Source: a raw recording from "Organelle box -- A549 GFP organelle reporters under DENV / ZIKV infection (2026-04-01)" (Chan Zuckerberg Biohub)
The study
Live A549 human lung adenocarcinoma cells, each well carrying one GFP-tagged organelle marker (SEC61B, TOMM20, EEA1 or CLTA), were imaged in 3D on a spinning-disk confocal. Replicate wells were uninfected, or infected with Dengue or Zika virus.

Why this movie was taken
It is one of 16 Zika fields with the TOMM20 marker (wells B5, B6), alongside 17 Dengue and 6 uninfected fields, collected so that organelles and cell shape can be compared between conditions; it was not chosen for what it shows. This field is from well B5. Left: GFP-TOMM20 (mitochondrial outer membrane), a maximum projection that may not span the cells' whole depth, gamma 0.7; the brightest parts can saturate. Right: label-free phase, one plane. There are only 4 frames, at 0, 6, 12 and 18 h after the first; filming began a few hours after virus was added, exact time and dose not given. 0.352 µm per pixel. No channel reports which cells are infected. Cells can move, divide or detach unseen between frames, and bleaching, drift and focus are uncorrected.

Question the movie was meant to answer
Over 18 h in a Zika-infected well, do the mitochondrial marker's distribution or brightness, or the cells' number and appearance in phase, change, and if so in which cells and when?

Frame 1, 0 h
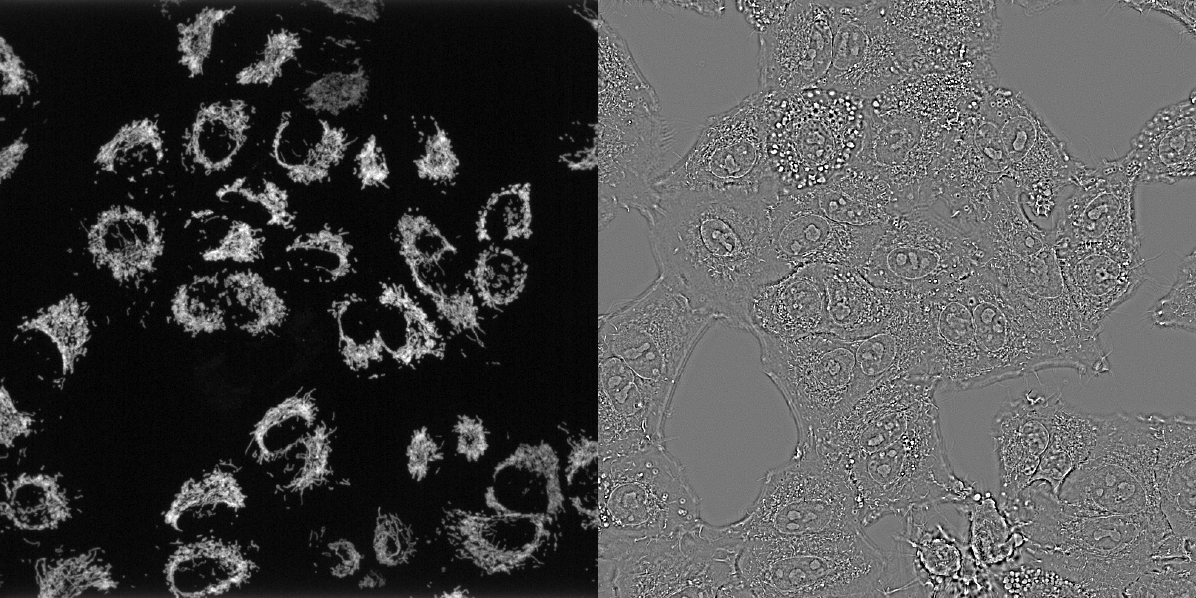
A549 cells, an epithelial-like lung cancer line, are growing here as a patchy, mostly attached sheet. TOMM20, a receptor of the import complex that brings nuclear-encoded proteins into mitochondria, marks the outer membrane, so the GFP shows mitochondrial shape and placement, not respiration. Mitochondria normally move along microtubules and balance fusion against fission. Zika replicates on remodelled, often perinuclear ER, and other studies report both mitochondrial elongation and fragmentation, depending on the cell (PMC7381349), as well as ER-derived vacuoles and death (PMC6971992). The experiment asks whether such changes emerge here.

At this starting point, a few hours after virus addition, most cells look intact: they are spread, with clear nuclei and nucleoli, and their mitochondria form dense tubular rings or one-sided caps around the nucleus. Several closely paired nuclei have mitochondria massed on their outer sides, perhaps recent daughters or binucleate cells. Two neighbours at the sheet's edge already carry shorter, separate mitochondria, so network shape varies from the outset.

One cell is packed with round, refractile vacuoles or droplets, yet its mitochondria still encircle the nucleus, and a second droplet-filled cell lies beside a ragged, contracted cluster below the lower gap. The cluster looks stressed, but at least one of its cells keeps long, thin, dim tubules, so it is not clearly dying. Infection could contribute, but nothing here identifies infected cells, and uninfected fields of this experiment also contain some droplet-rich and contracted cells.

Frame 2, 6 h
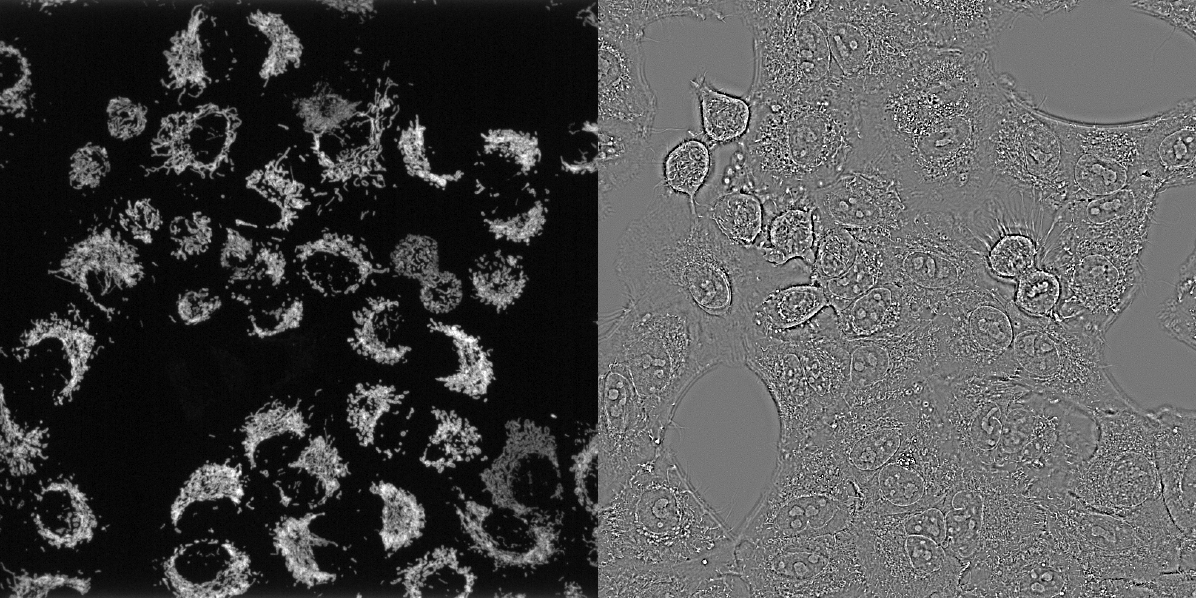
The sheet is growing and spreading more than it is dying. Near the right-hand gap, a touching pair of rounded cells, one trailing retraction fibres, is probably finishing division: in one of them a condensed chromosome bar lies across the axis joining the pair, although its partner's chromosomes are not resolved. Both contain short, evenly scattered, dimmer mitochondria. In other cells, mitotic phosphorylation of Drp1 drives fission, which helps both daughters inherit mitochondria (PMC8595210); dimness here may reflect dispersal through taller cells. At the upper left, several other rounded cells hold compact mitochondrial balls but show no chromosome bar; they may be recent daughters respreading, or cells contracting under stress.

Elsewhere most cells keep perinuclear caps or rings, so there is no shared shift toward fragmentation. The exception is a pair beside the lower gap, which cells have now closed: mitochondria that were compact and tubular at 0 h are now many short, rounded, separate units, so fission has probably outpaced fusion there. Spread cells with bright mitochondria occupy the ragged cluster's site; it may have respread, or detached and been replaced. Where the heavily vacuolated cell lay, a mitochondrial ring of similar shape encircles a nucleus, now looser and with longer tubules, and the refractile vacuoles are mostly gone. This is probably the same cell recovering, though replacement is possible. No infection effect is evident.

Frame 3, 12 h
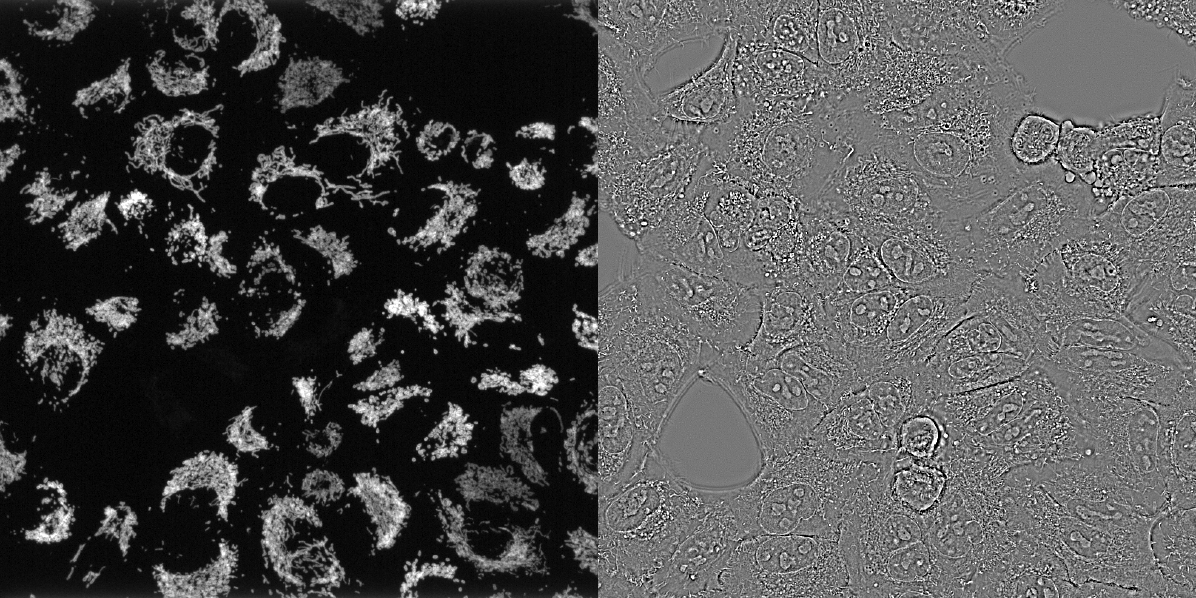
The sheet is still proliferating and spreading. The earlier rounded pair has left its site, as expected after division. Cells have narrowed the gaps, and a new rounded, touching pair in the lower centre holds dim, short mitochondria; bar-like chromatin across each cell, facing its partner, makes a fresh division likely. Rounded cells by the upper-right gap instead have mitochondria ringing a clear centre and one is blebbing, so they may be further along in division or stressed, like their granular neighbour.

The upper-left rounded group has had mixed outcomes. None now stands tall, and spread cells occupy part of its area, but granule-filled cells with compact or punctate mitochondria lie where two of the rounded cells stood. If they are the same cells, that rounding was partly stress rather than division; six-hour gaps prevent certainty, and no marker links them to Zika.

Mitochondrial shape is diverging between cells. Two in the upper centre and the formerly vacuolated cell's successor have long tubules, while several in the crowded centre and right hold bright, compact clumps of short, rounded mitochondria, and the pair by the closed lower gap remains fragmented. Clumping could reflect less room to spread, fission under stress, or infection. Dim cells persist at lower right, suggesting lasting differences in TOMM20 expression rather than progressive loss.

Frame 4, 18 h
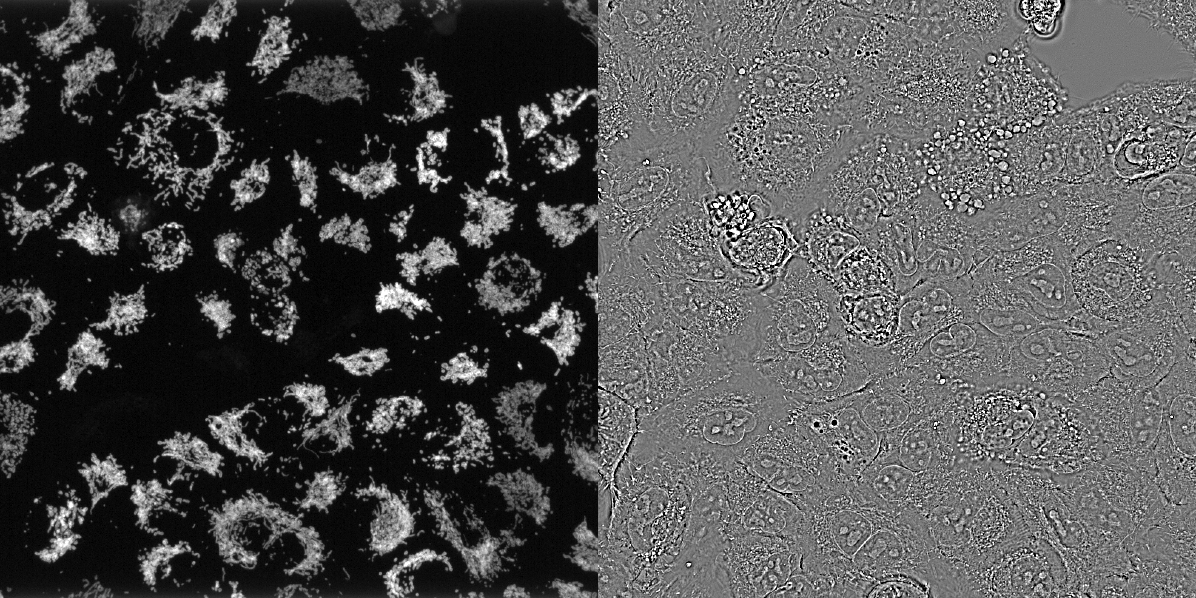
The sheet keeps spreading, and cells have closed the upper-left and lower-left gaps, but local signs of stress are now clearer. Several upper-centre and upper-right cells carry numerous round vacuoles or droplets, yet remain spread and keep perinuclear mitochondria. Near the left-centre, a shrunken, bleb-like body has only a faint TOMM20 haze, so that cell is probably dying. It lies where a rounded cell stood at 6 h and a granule-filled one at 12 h, so decline there may have taken many hours; granular neighbours hold short, scattered mitochondria. A refractile body at the upper-right gap may be another dying cell. The pair by the closed lower gap, fragmented since 6 h, is now granular as well.

Across the centre and right, more cells have compact clumps of short, rounded mitochondria, and long tubules are scarce in the upper centre where they were prominent at 12 h, though the large cell at the upper left keeps a loose, branched network. Fission may outpace fusion in some cells, but mitochondria also shorten over 18 h in two uninfected fields as the cells crowd, so the general trend needs no infection. TOMM20 brightness shows no general loss: within mitochondria it is nearly unchanged since 0 h. In other studies Zika causes ER-derived vacuolation (PMC6971992), making infection plausible, but uninfected cells here can also be droplet-rich, and lipid droplets, lysosomal swelling or culture stress remain possible. Linking these changes to Zika requires an infection marker.

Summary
TOMM20 marks the mitochondrial outer membrane, so its pattern reflects mitochondrial fusion, fission and transport, which respond to division, crowding, stress and possibly infection. At 0 h the A549 cells formed a patchy sheet, most with tubular perinuclear rings or caps; two cells were packed with droplets or vacuoles, and a ragged cluster bordered the lower gap. By 6 h cells had filled that gap, and a pair beside it had switched from compact tubules to short, separate mitochondria. A touching rounded pair with dim mitochondria, one cell showing a chromosome bar, suggested division. At 12 h a new dividing pair had appeared, a few upper cells held long tubules and many crowded cells held compact clumps. By 18 h the sheet was nearly confluent, with more cells than at the start. Several upper cells were vacuolated and at least one left-centre cell was probably dying, where rounded and then granular cells had been. Proliferation therefore continued as stress appeared locally. Six-hour gaps hide most individual histories, and infection status is unknown.

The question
The movie answers this partly. Cell number rises from 0 to 18 h and cell-free gaps shrink from roughly 16% of the field to about 2%. Mitochondrial distribution changes in subsets: rounded cells at 6 and 12 h disperse or ball up their mitochondria, one neighbouring pair is fragmented from 6 h onward, upper cells have long tubules at 6 to 12 h, and compact clumps become common in the crowded centre and right at 12 to 18 h. TOMM20 brightness within mitochondria hardly changes, while the area it covers grows by more than a third. Vacuolation is conspicuous in two cells at 0 h and several at 18 h, when probable death is also seen. The movie cannot say whether Zika causes any of this, because no infected cells are marked. Two uninfected fields also fill in, keep or gain TOMM20 signal and show shortening mitochondria, and contain some droplet-rich cells, so most field-wide changes fit growth and crowding. In another A549 study, Zika at one infectious unit per cell caused morphological decline only from about 24 h after infection (PMC9431523), so this recording may end before strong effects.

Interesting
1. A vacuole-filled cell at 0 h has apparently cleared its refractile vacuoles by 6 h: a mitochondrial ring of similar shape stays at its site in all frames, loosening into longer tubules by 6 to 12 h, and vacuoles are there again at 18 h. Vacuolation may be reversible, though replacement is possible. Low to moderate confidence. Image every 10 minutes with ER, lysosome and lipid-droplet dyes plus Zika envelope or NS3 staining.

2. A cell with dim TOMM20 remains at a similar upper-centre site in all four frames, and dim neighbours persist at lower right. This suggests stable, perhaps inherited, differences in tagged-protein expression, though thickness and focus contribute. Moderate confidence. Track lineages and compare GFP with a second mitochondrial marker and total TOMM20.

3. Several neighbouring upper-left cells are rounded together at 6 h. By 12 h some of their area holds spread cells, but two of their sites hold granule-filled cells, and one of these sites holds a probably dying cell at 18 h. Relatives may divide together, or a local stress may kill some and spare others. Low to moderate confidence. Use a cell-cycle reporter and a death dye with frequent imaging, in infected and uninfected wells.

